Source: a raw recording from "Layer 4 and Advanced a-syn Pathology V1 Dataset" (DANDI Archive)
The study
Alpha-synuclein preformed fibrils, which seed Lewy-like aggregates, were injected into mouse primary visual cortex (V1). Neuronal calcium was then imaged in vivo, in layer 4 at 3-6 months and in another mouse line at a later stage.

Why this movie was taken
It is one of many runs collected to follow V1 activity after injection, not chosen for what it shows. Live Scnn1a-Cre:GCaMP8s mouse 1270, 3 months after injection; the file does not say whether it got fibrils or was a control. Two-photon imaging of GCaMP8s, targeted mainly to layer 4 excitatory neurons; it brightens when they fire and does not label aggregates. The run is labelled DG, read as drifting gratings; stimulus times are not stored. Left: fluorescence, fixed contrast. Right: same field, dF/F above each pixel's 30th percentile, black 0% to white +136%; fine speckle is noise, embossed edges are tissue motion. The clip covers 0-59.6 s of a longer run, 150 frames, about 0.4 s apart, each averaging 4 raw frames (10 Hz), so fast events are blurred. Frames are rigidly aligned, downsized and smoothed. Scale not recorded; orientation may be rotated or mirrored.

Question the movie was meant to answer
Which labelled V1 neurons change in calcium signal during a visual stimulation run, when, and are the changes shared or separate?

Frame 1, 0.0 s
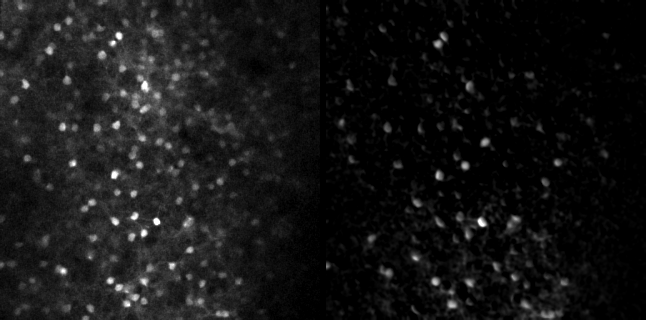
The labelled cells are probably mostly layer 4 excitatory neurons of V1, the main cortical target of visual input from the thalamus. When such a neuron spikes, calcium enters through voltage-gated channels, binds GCaMP8s and brightens the cell body, then is pumped out, so the signal outlasts the spikes. Mouse V1 neurons are often tuned to orientation or direction, so drifting gratings would be expected to recruit different subsets in turn, while running or arousal can shift many together. The run asks who responds and who responds together; whether this mouse carries seeded synuclein is unknown, and GCaMP would not show it.

At the start, a scattered minority of neurons already holds calcium above its own low baseline. In the dF/F view these are compact somata, including a touching pair and several isolated cells, separated by quiet tissue. Many somata that are bright in raw fluorescence are weak or dark here, so their brightness probably reflects indicator level or steady calcium rather than a current rise. At one end of the field, faint elevation also spreads between somata, perhaps from neuropil activity, though noise or motion could contribute; the thin crescents elsewhere may be motion. One frame cannot show whether these signals are rising or decaying, or stimulus-driven.

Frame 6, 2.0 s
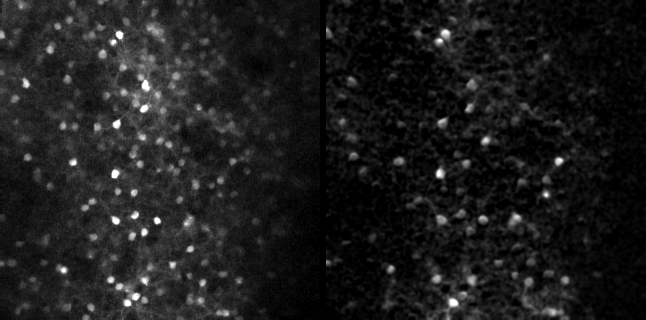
Activity is changing hands within the population: a subset of neurons is recruited while others return toward baseline. From about 1.2 s, and more clearly by 1.6 s, two neighbouring somata in the middle of the field that were weak at the start gain calcium, and by 2.0 s a small, separate cell has joined them. Several already active cells, including the touching pair, climb further. In contrast, the neuron that was among the strongest at the start falls early and then stays moderate, while another stays elevated throughout, probably through continued firing. Such mixed timing argues against one signal driving every cell equally.

From 1.6 s, weak signal also spreads through tissue between somata, probably as axons and dendrites become active together with a visual or arousal input, and fine processes show beside two active cells. A small focus shift could contribute. The initial crescents largely vanish by 0.4 s, supporting motion as their cause.

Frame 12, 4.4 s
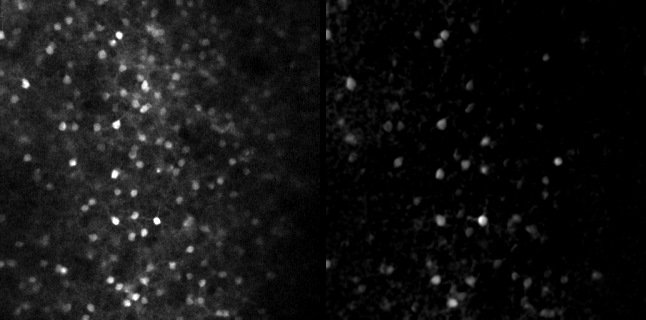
The shared rise is subsiding, leaving a few neurons active on their own schedules. Signal between somata weakens from about 3.2 s and is nearly gone over much of the field by 4.4 s, while many somata dim too, including the touching pair and the small cell recruited by 2.0 s. This fits a falling common input, with calcium pumped out as firing slows, though a slight focus shift could also lower the whole field.

Against that decline, one mid-field neuron strengthens from 3.6 s and becomes the brightest responder by 4.4 s. Thin processes light up beside its soma, probably dendrites filling with calcium as spikes travel back into them. A small soma nearby switches on abruptly at 4.0 s and has already weakened at 4.4 s, suggesting a brief burst, and a neuron near the field's edge also climbs. An irregularly shaped neighbour instead peaks around 2.4–2.8 s, then fades. Separate responses thus ride on a shared component; different grating preferences could explain this, but stimulus times are missing.

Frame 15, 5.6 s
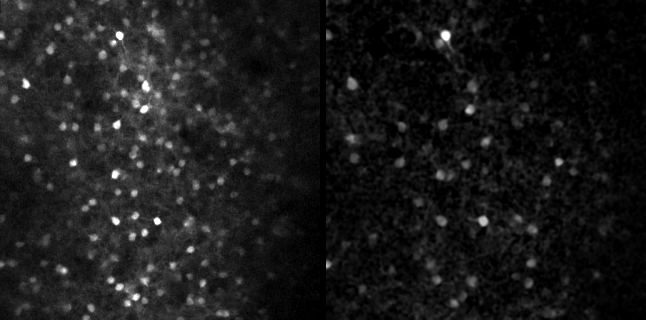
A second wave of shared activity is building, and one neuron is responding far more strongly than the rest. One member of the touching pair starts climbing by 4.8 s and becomes the brightest responder by 5.6 s, while its partner rises only slightly, around 5.2 s, and then eases. Contact between the two cell bodies therefore does not make them fire alike. Thin processes leaving the active soma brighten with it, probably dendrites filling with calcium during a strong burst.

Farther along, two neighbours diverge: one rises by 4.8–5.2 s and then eases, while the other keeps gaining to 5.6 s. The previous leader in mid-field stays high, probably still firing, as several somata nearby and at the lower end of the field fade.

Weak signal between somata returns from 5.2 s and is widespread by 5.6 s, now reaching tissue that was quiet at 4.4 s. Renewed visual or arousal input could do this, though a focus shift remains possible.

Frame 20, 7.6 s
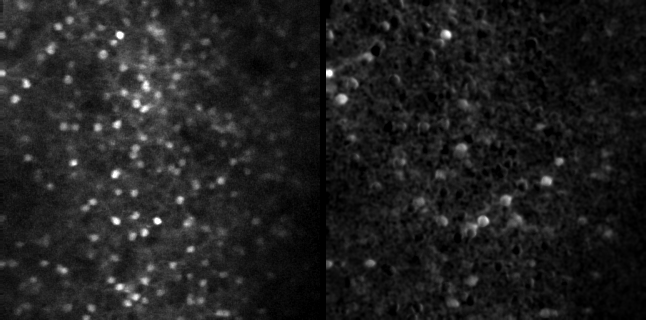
Activity is passing to new neurons as the strongest burst ends. The bright member of the touching pair stays high to about 6.8 s, then eases by 7.6 s. Its thin processes have mostly faded by then, probably because calcium clears faster from narrow dendrites than from the soma. Near one edge, two neighbours trade places: the brighter one weakens after 6.4 s as the other climbs from 6.0 s. A cell at the border rises from 6.4 s and is very bright by 7.2–7.6 s. At 7.6 s a straight process lights up between it and another soma farther in, which is brightening too, so this may be a dendrite of either cell carrying its burst. In mid-field, one soma strengthens from about 6.8 s and another from 7.2 s, beside the earlier leader, which remains elevated.

From 6.4 s, soma-shaped dark gaps and crescents show the tissue shifting, perhaps as the mouse moves. Some fading may therefore be cells leaving focus, and movement may inflate the continuing signal between somata.

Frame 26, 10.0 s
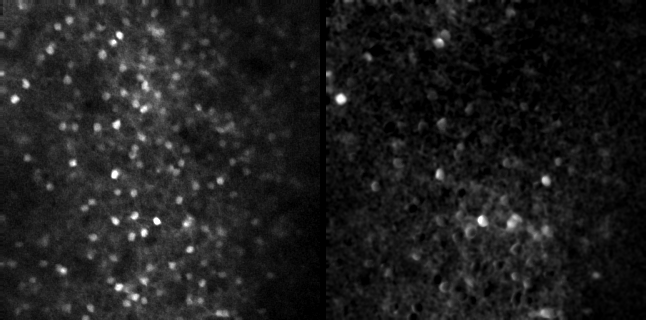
Activity keeps passing between neighbours, and the touching pair now shows this most clearly. The member that led the earlier burst declines through 8.4–9.2 s, while its partner rises from about 9.2 s and is the brighter of the two by 10.0 s. The cells therefore respond in sequence, perhaps because they prefer different gratings, though that cannot be tested here.

Near the edge, the border cell holds its calcium to about 9.2 s, then fades. The soma at the inner end of the process peaks at 8.4–8.8 s and fades from 9.2 s. The process between them is largely gone by 8.4 s while both somata are still bright, fitting faster clearance from thin dendrites. A third neuron, beside the border cell, strengthens by 8.0–8.4 s and stays high, probably still firing. In mid-field, two somata decay after 8.0 s, while the long-active leader and another neuron stay elevated.

From 9.6 s, an irregular group of cells beside that leader brightens, and by 10.0 s the surrounding tissue glows too while much of the upper field stays quiet. This suggests locally shared input, but crescents at 8.0 s and again at 9.6–10.0 s mean tissue movement may contribute.

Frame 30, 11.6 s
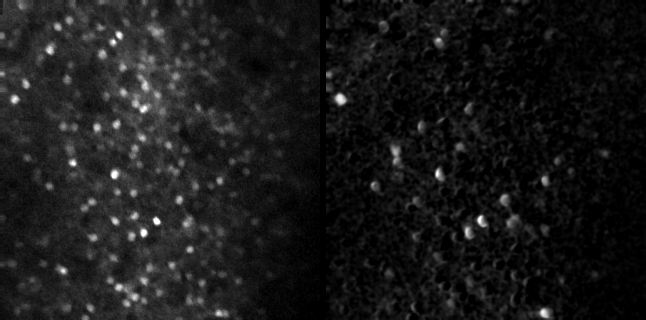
One neuron beside the long-active mid-field leader fires a strong, brief burst as the local shared rise collapses. Its soma is only modestly elevated at 10.0 s but among the brightest by 10.4 s, when thin processes extending from it in two directions also light up, probably dendrites invaded by back-propagating spikes. Most of their length fades by 10.8 s, while the soma declines more gradually through 11.6 s, again fitting faster clearance from thin branches. The leader stays high throughout, so these close neighbours differ in timing.

The surrounding tissue glow is strongest around 10.4 s and mostly gone by 11.2–11.6 s, and the irregular group fades with it, as if a common local input had ended. A soma just above that group instead climbs steadily, and two adjacent cells farther across the field rise in turn. Crescents from 10.8 s show renewed tissue movement, so focus loss may exaggerate the general dimming, but it cannot easily explain these opposing changes.

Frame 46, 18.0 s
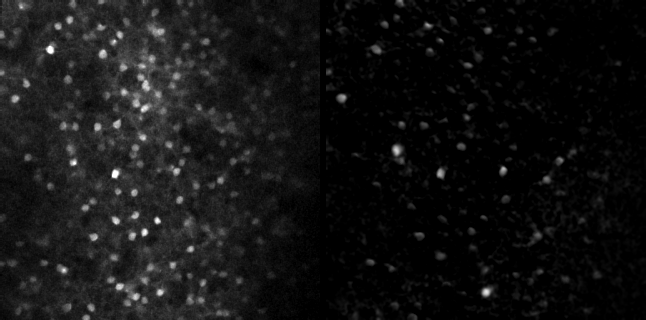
The population is settling into a few neurons with prolonged responses while shorter ones end. A cell near the lower end of the field, quiet at 11.6 s, is the strongest responder there by 12.8 s. A thin branching process running from it lights up at 12.4–12.8 s, has largely emptied by 13.6 s, then fills again at 14.0–14.4 s and is gone by 14.8 s, yet the soma stays high beyond 17 s and has only eased by 18.0 s. The refilling probably marks a second burst, and supports continued firing rather than slow clearance as the cause of the plateau. A neuron farther up, strengthened by 12.8 s, also sustains its signal.

Two close mid-field neighbours, bright at 11.6 s, instead dim substantially by 13.6 s, and the irregular group beside them also fades. One of the pair partly recovers at 14.4 s as the other keeps falling. Another soma above that group is modest at 12.8 s, weakens, then rises again by 16.8 s, suggesting a separate second burst.

Tissue movement is strongest at 14.8–16.8 s. By 18.0 s the tissue between somata has darkened although the cells are better aligned than at 16.0 s, so common neurite activity has probably waned. The small somata left standing out need not be newly recruited.

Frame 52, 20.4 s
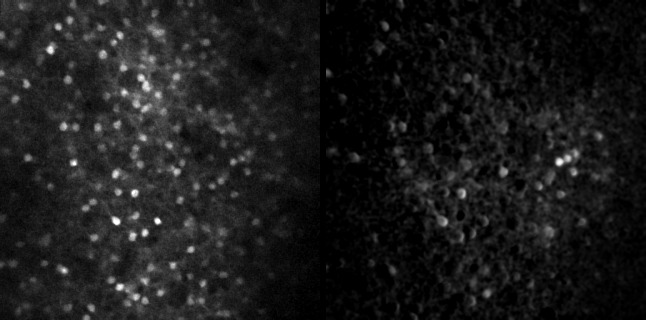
Activity shifts to a row of neighbouring neurons that light up in overlapping turns. One soma climbs from 18.4 s and is by far the strongest responder at 19.2–19.6 s, probably through a sustained burst. Two cells on one side of it are modestly active by 19.2 s and fade after 19.6 s, while a cell on the other side rises by 20.0 s and the next one joins by 20.4 s. This could reflect input moving across the local map or neighbours with different tuning; one short sequence cannot establish a travelling wave.

Meanwhile the lower cell's plateau ends: its signal falls steadily, to about half by 18.8 s, as expected if firing stops, and two earlier mid-field responders also decay.

Signal between somata returns from 19.2 s and is widespread by 20.4 s, perhaps from shared visual or arousal input. Embossed crescents and soma-shaped gaps at 20.0–20.4 s show tissue moving, so part of this rise may be displacement. Two mid-field somata brighten late. One already shows a thin process joined to it at 20.4 s, which displacement would not easily produce, so it is probably starting to fire.

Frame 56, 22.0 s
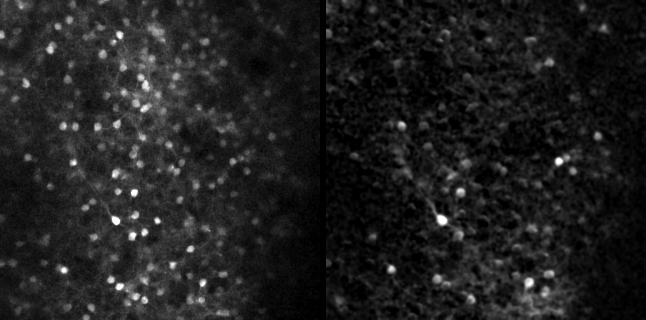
One mid-field neuron fires a strong burst that fills its dendrite with calcium. Its soma is up at 20.8 s, changes little through 21.6 s, then jumps to among the strongest responses by 22.0 s. A long process leaving it is already faintly visible at 20.8 s, weak at 21.2–21.6 s and clear at 22.0 s in raw fluorescence too, probably a dendrite invaded by back-propagating spikes. A nearby soma stays elevated throughout, and both cells look compact at 22.0 s, as expected for real activity.

In the row of neighbours, the leading cell holds its calcium and the next one stays moderately active, while a cell on the other side fades, so these neighbours now differ in response duration.

Shared signal between somata dips in mid-field as it builds at the lower end at 21.6 s, but by 22.0 s it is raised across the whole field, most at the lower end, where several cells brighten abruptly. Common input could recruit them, but crescents through 21.6 s leave a movement contribution possible.

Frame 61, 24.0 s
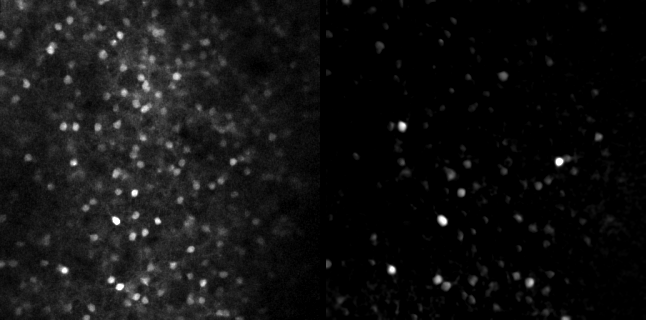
The burst neuron in mid-field keeps its soma calcium high while its dendrite empties. The process is still clear at 22.8 s, faint by 23.2–23.6 s and gone at 24.0 s, again fitting faster clearance from thin branches, perhaps with continued firing sustaining the soma. A neuron farther up dips at 22.4 s, then climbs from 22.8 s into one of the strongest responses, and another in the upper field rises modestly by 23.6 s. One lower-end cell instead eases after 22.8 s, so responses remain staggered.

Signal between somata peaks at 22.8 s in upper, middle and lower field alike, strongest below, and thins everywhere by 23.6 s. At 24.0 s nearly all background falls below baseline, even in quiet regions. The cells keep their outlines and alignment, so a focus shift is unlikely to explain the drop. Shared neurite activity probably falls: the speed suits jGCaMP8s, whose signal halves in about 0.2 s in fly visual neurons [PMC10060165], and mouse V1 neuropil is coherent over at least 200 µm [PMC5519560]. A brief loss of brightness cannot be fully excluded.

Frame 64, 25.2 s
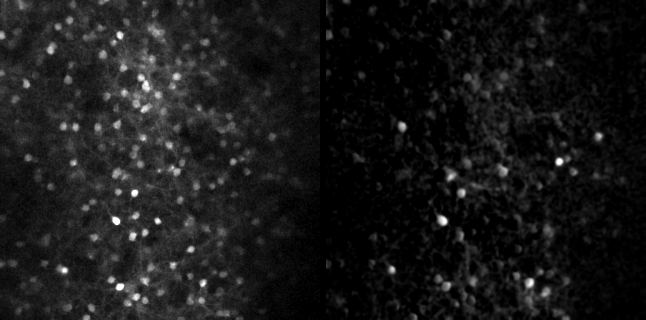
Shared signal returns abruptly after about a second of near-silent background, while a few neurons keep firing patterns of their own. Tissue between somata stays below baseline through 24.8 s, then by 25.2 s a patchy glow covers the central and lower field and fine processes stand out in raw fluorescence too. Axons and dendrites are probably being driven together by visual or arousal input. Crescents at 24.4–24.8 s show only a slight sideways shift, and the cells are no sharper after the rise than before it, so a return to focus is unlikely to be the main cause.

The mid-field burst neuron and another far across the field stay bright throughout, probably through continued firing, so they do not depend on the shared signal. An irregularly shaped mid-field cell strengthens from 24.8 s, and a soma across from it joins at 25.2 s. Two lower-end neurons and the strong neuron farther up dim during the lull. One lower-end cell and the upper one partly recover at 25.2 s, as another lower-end cell brightens, so these cells do follow the shared signal in part. The upper-field neuron that rose by 23.6 s has faded by 24.4 s, suggesting a short response.

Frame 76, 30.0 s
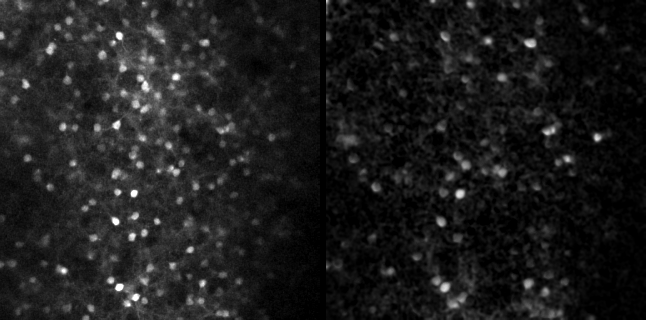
Shared signal ebbs briefly around 27 s, then rebuilds as a new group of upper-field neurons is recruited. Glow between somata persists weakly to 26.4 s, thins at 26.8–27.2 s and returns at 27.6 s. It covers the central and upper field at 28.4–29.2 s and by 30.0 s the lower field as well. Common visual or arousal input could drive this, though crescents at 27.6–28.4 s show tissue movement. Movement alone would not explain one upper soma that climbs from 28.4 s to a strong response at 30.0 s, bright in raw fluorescence too. A close pair below it joins from about 29 s, while an adjoining cell peaks then and fades.

Two near neighbours farther across swap dominance: one decays by 27.6 s, and the other leads from 28.4 s. Their staggered calcium suggests separate inputs or tuning. The mid-field burst neuron finally eases after about 28 s, probably as firing slows, while the neuron just above it, active since the earlier wave, peaks at 29.6 s and overtakes it. A lower-end neuron climbs to a peak at 27.6–28.4 s. The neuron nearest the dim edge stays high throughout, probably through continued firing.

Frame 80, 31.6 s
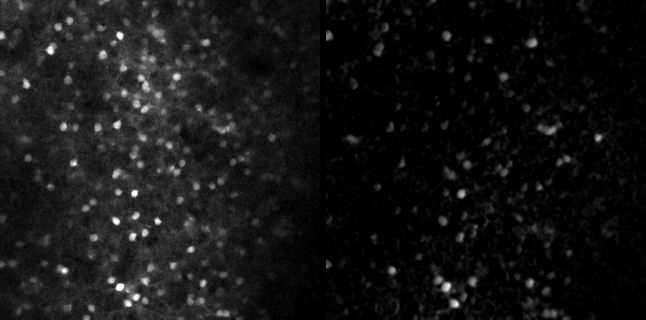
Activity concentrates in a small lower-end cluster as most other responses wind down. One soma there climbs from about 30.4 s and matches or exceeds its bright neighbour by 31.2–31.6 s, with raw fluorescence rising too. Another cell beside them emerges at 30.8 s and is still visible at 31.6 s, so close neighbours are recruited in turn, perhaps by overlapping local input. Farther up, the upper-field responder declines, and the close pair below it and the neuron nearest the dim edge are high at 30.4 s before weakening. A mid-field soma rises only briefly, at 30.4–30.8 s. The long-active burst neuron keeps fading, to about a third of its peak signal by 31.6 s, as expected if its firing is ending; the neuron just above it is now the more prominent of the two.

Faint signal between somata, including a thin process, appears in the lower-central field at 31.2 s. By 31.6 s nearly all background drops below baseline. Slivers edge many somata, showing a small displacement, but the cells remain well aligned, so waning shared neurite activity is more likely than loss of focus. It may also account for some of the somatic dimming.

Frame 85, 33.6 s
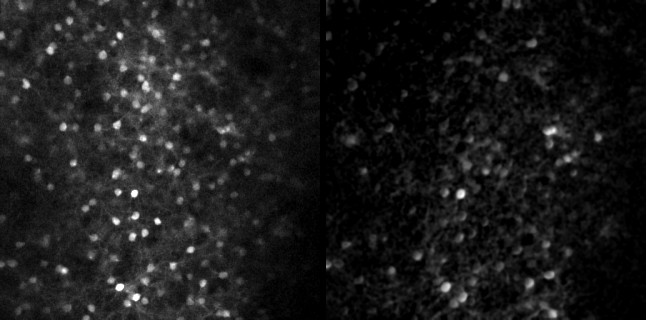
The population passes through a quiet spell of more than a second, then shared activity returns while individual neurons follow their own courses. From 32.0 to 32.8 s, tissue between somata stays below baseline and most active cells dim. The cells stay compact and as well aligned as at any time so far, so this is probably a real lull in neurite activity, perhaps as common visual or arousal input wanes; a brief brightness loss is less likely but not excluded.

During the lull, one soma near the lower cluster switches on by 32.0 s and holds its calcium to 33.2 s, so firing does not stop everywhere. Both leaders of the cluster fade, one sooner than the other, and the later one rebounds by 33.6 s.

By 33.6 s, glow spreads across the central and lower field. The neuron just above the earlier mid-field burst neuron, which had been easing since 29.6 s, jumps to one of the strongest responses, probably with renewed firing, and a cell group toward the dim edge brightens equally. The former burst neuron takes no part: its calcium has drained steadily since 31 s and is near baseline by 33.6 s. Crescents at 33.2–33.6 s mean movement may exaggerate some of this turnover, but not that slow decline.

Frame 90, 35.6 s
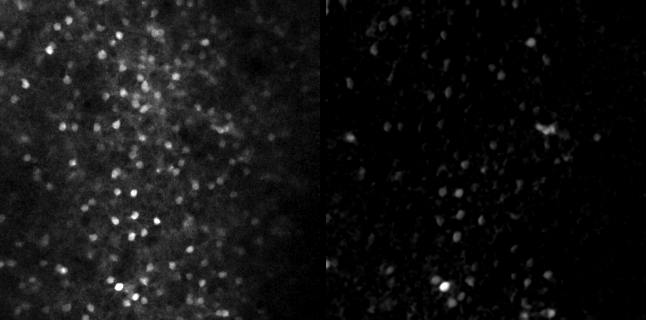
The lead passes from the mid-field neuron above the former burst cell to one of the lower-cluster neurons, while the shared signal lasts just over a second and then collapses. The mid-field neuron's calcium falls from 34.4 s, so its renewed firing was probably brief. The lower neuron climbs through 34.4–34.8 s and remains the strongest responder at 35.6 s, even as the background vanishes, which points to continued firing. Faint branching signal beside it around 34.4–34.8 s may be its dendrites or local neuropil.

Two somata just below the mid-field neuron rise modestly by 34.4 s as it begins to fade, then ease. Toward the dim edge, one cell group holds its calcium to about 34.8 s while the smaller group beneath it fades sooner, so neighbouring groups also differ in duration.

Signal between somata thins by 35.2 s and drops below baseline at 35.6 s, probably as common input wanes. Crescent or teardrop outlines show that the tissue is slightly displaced, but the cells are no less well aligned than during the preceding glow, so a focus shift is a weaker explanation.

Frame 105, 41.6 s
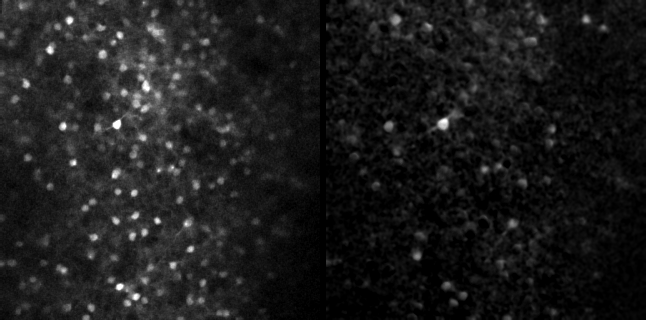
A deep lull gives way to shared activity that shifts from the lower to the upper field and ends with one neuron bursting. At 36.8–37.6 s, tissue between somata is below baseline and few cells stand out. The background has fallen to nearly the same level as in the lulls at 24.4 and 32.4 s, and the cells stay well aligned. A common floor is expected when shared neurite activity stops, and is harder to explain by chance shifts of focus. The lower-cluster leader fades from its peak, while a soma just above it strengthens by 37.6 s.

Signal between somata returns in the lower field at 38.0–38.4 s, fades, then favours the middle and upper field by 40.8–41.6 s as the lower end quiets, perhaps from local inputs recruited in turn.

Within that later phase, one mid-field neuron leads at 40.4–40.8 s. A neighbour rises by 40.8 s and is the strongest responder at 41.6 s as the first fades, so the two respond out of step. Processes on opposite sides of the new leader's soma brighten in raw fluorescence too, probably dendrites invaded by back-propagating spikes. A third neuron in the upper field is climbing as well.

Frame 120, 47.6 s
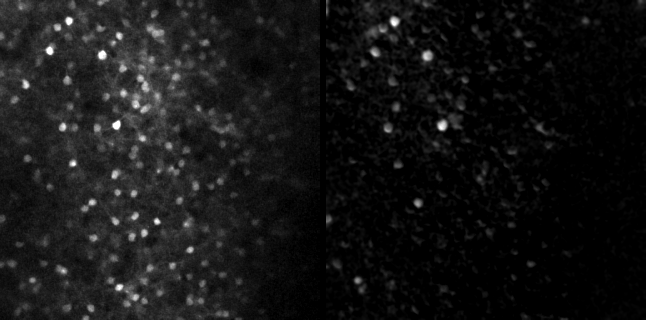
The burst neuron fires a second time while neurons in the upper field are recruited one after another. Its calcium stays high to 42.8 s, falls sharply by 43.6 s with its processes no longer distinct, then climbs from 44.4 s to a broad peak around 45–47 s. Processes on both sides of the soma light up again, probably as renewed spiking invades its dendrites; they have largely faded by 47.6 s while the soma remains high. Motion could deepen the dip, but an upper neuron is strengthening as it fades.

Another upper neuron became the strongest responder by 42.4–42.8 s and stays strong through 47.6 s. The one that strengthens during the dip peaks at 43.6 s, then eases. A third climbs from 44.0 s and is still high at 47.6 s. Two cells farther down peak near 46.4 s, so responses remain staggered.

Shared signal between somata favours the upper field, thins by 44.4 s, partly returns at 45.6–47.2 s, then drops toward baseline at 47.6 s. Slivers at 43.6–44.8 and 47.6 s show tissue movement that may contribute to these drops.

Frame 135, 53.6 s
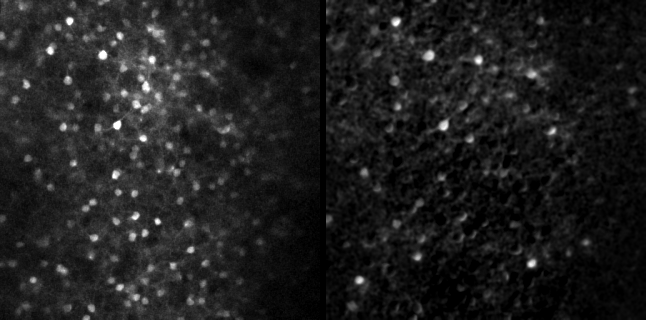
The burst neuron in mid-field responds strongly again after a weaker response, as a new set of neurons joins it. Its calcium runs down to 49.2 s, partly recovers at 49.6–50.8 s, sinks to a low at 52.0–52.4 s, and is strong again by 53.2–53.6 s, when processes brighten on opposite sides of its soma in raw fluorescence too, probably its dendrites refilling during renewed spiking. Counting the weaker response, it has been active about every 4 s since 41.6 s. That would suit a neuron driven by successive stimulus trials, but stimulus times are missing.

Two somata in the upper field strengthen together from 52.8 s, and one at the lower end appears abruptly at 53.2 s. A cell toward one side instead responds mainly at 49.2–50.8 s, while an upper neuron stays strong from 49.2 s onward.

From 48.0 to 49.2 s nearly all background falls below baseline and even sustained somata dim, then recover by 49.6 s. The cells stay well aligned, and the loss is about three times larger in the most active part of the field than in the quiet part, which suits a lull in shared activity better than a focus or brightness change. Shared signal returns patchily, then broadly at 53.6 s, though embossed edges there mean motion contributes.

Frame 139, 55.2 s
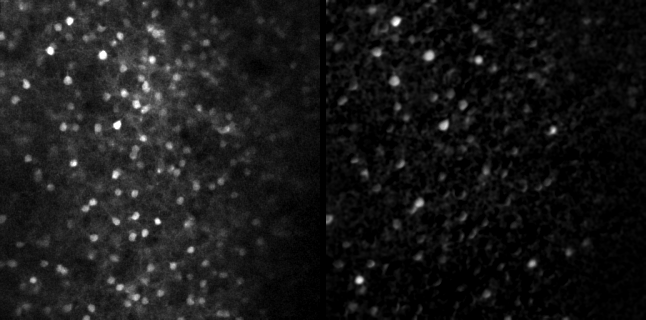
The burst neuron's latest response begins to wind down as neighbours are recruited in turn. Its soma stays strong through 54.8 s and eases at 55.2 s. Its processes blur at 54.0 s, show again at 54.4–54.8 s and are gone at 55.2 s; since crescents mark the strongest tissue movement so far, the gap is more likely displacement than a pause in firing. Of two close neighbours, the one below fades by 54.4 s while the one above rises from 54.0 s and peaks near 54.8 s.

An upper neuron climbs to a strong response at 54.4 s, when a thin process extends from its soma, probably a dendrite invaded by spikes. That process soon fades, but the soma stays high. A lower-field neuron builds steadily to about 55 s, while a small mid-field soma responds only briefly, at 54.0–54.8 s. One lower-end neuron decays after 54.0 s as another holds its calcium throughout, so their firing is separate.

Shared signal thins by 55.2 s, with many small somata left standing out. Alignment is still poor here, so tissue movement may add to waning input.

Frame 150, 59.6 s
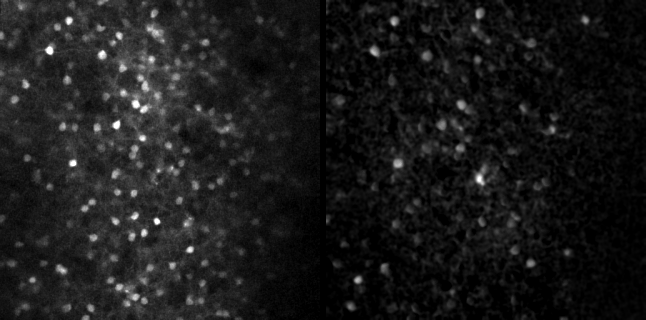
A small mid-field neuron fires again, and then a structure beside it becomes the new leader as earlier responders run down. The small soma that had responded briefly at 54–55 s brightens again by 56.4 s, peaks around 57 s and holds calcium through 58.8 s. At 59.2–59.6 s the strongest signal comes instead from just below it, where little had been visible. Branched signal there is probably a second small neuron with its nearest dendrites, so neighbours again respond in turn. Two neurons above are out of step: one rises by 56.4 s and stays elevated, while the other, the repeatedly bursting neuron, responds once more at 58.4–58.8 s and then drops, about 4 s after its previous response. The lower-field neuron that built to about 55 s decays over roughly four seconds, while a lower-end neuron remains active. From 58.0 s, an upper neuron and another toward the dim edge join together.

Shared signal starts in the lower field at 56.0 s, is widespread by 57.6 s, nearly vanishes at 58.8 s and returns by 59.6 s. Crescents, especially at 56.0–58.0 s, keep motion a contributor. Across the minute, mostly separate, staggered responses ride on this shared component; without stimulus times, neither can be assigned to the gratings.

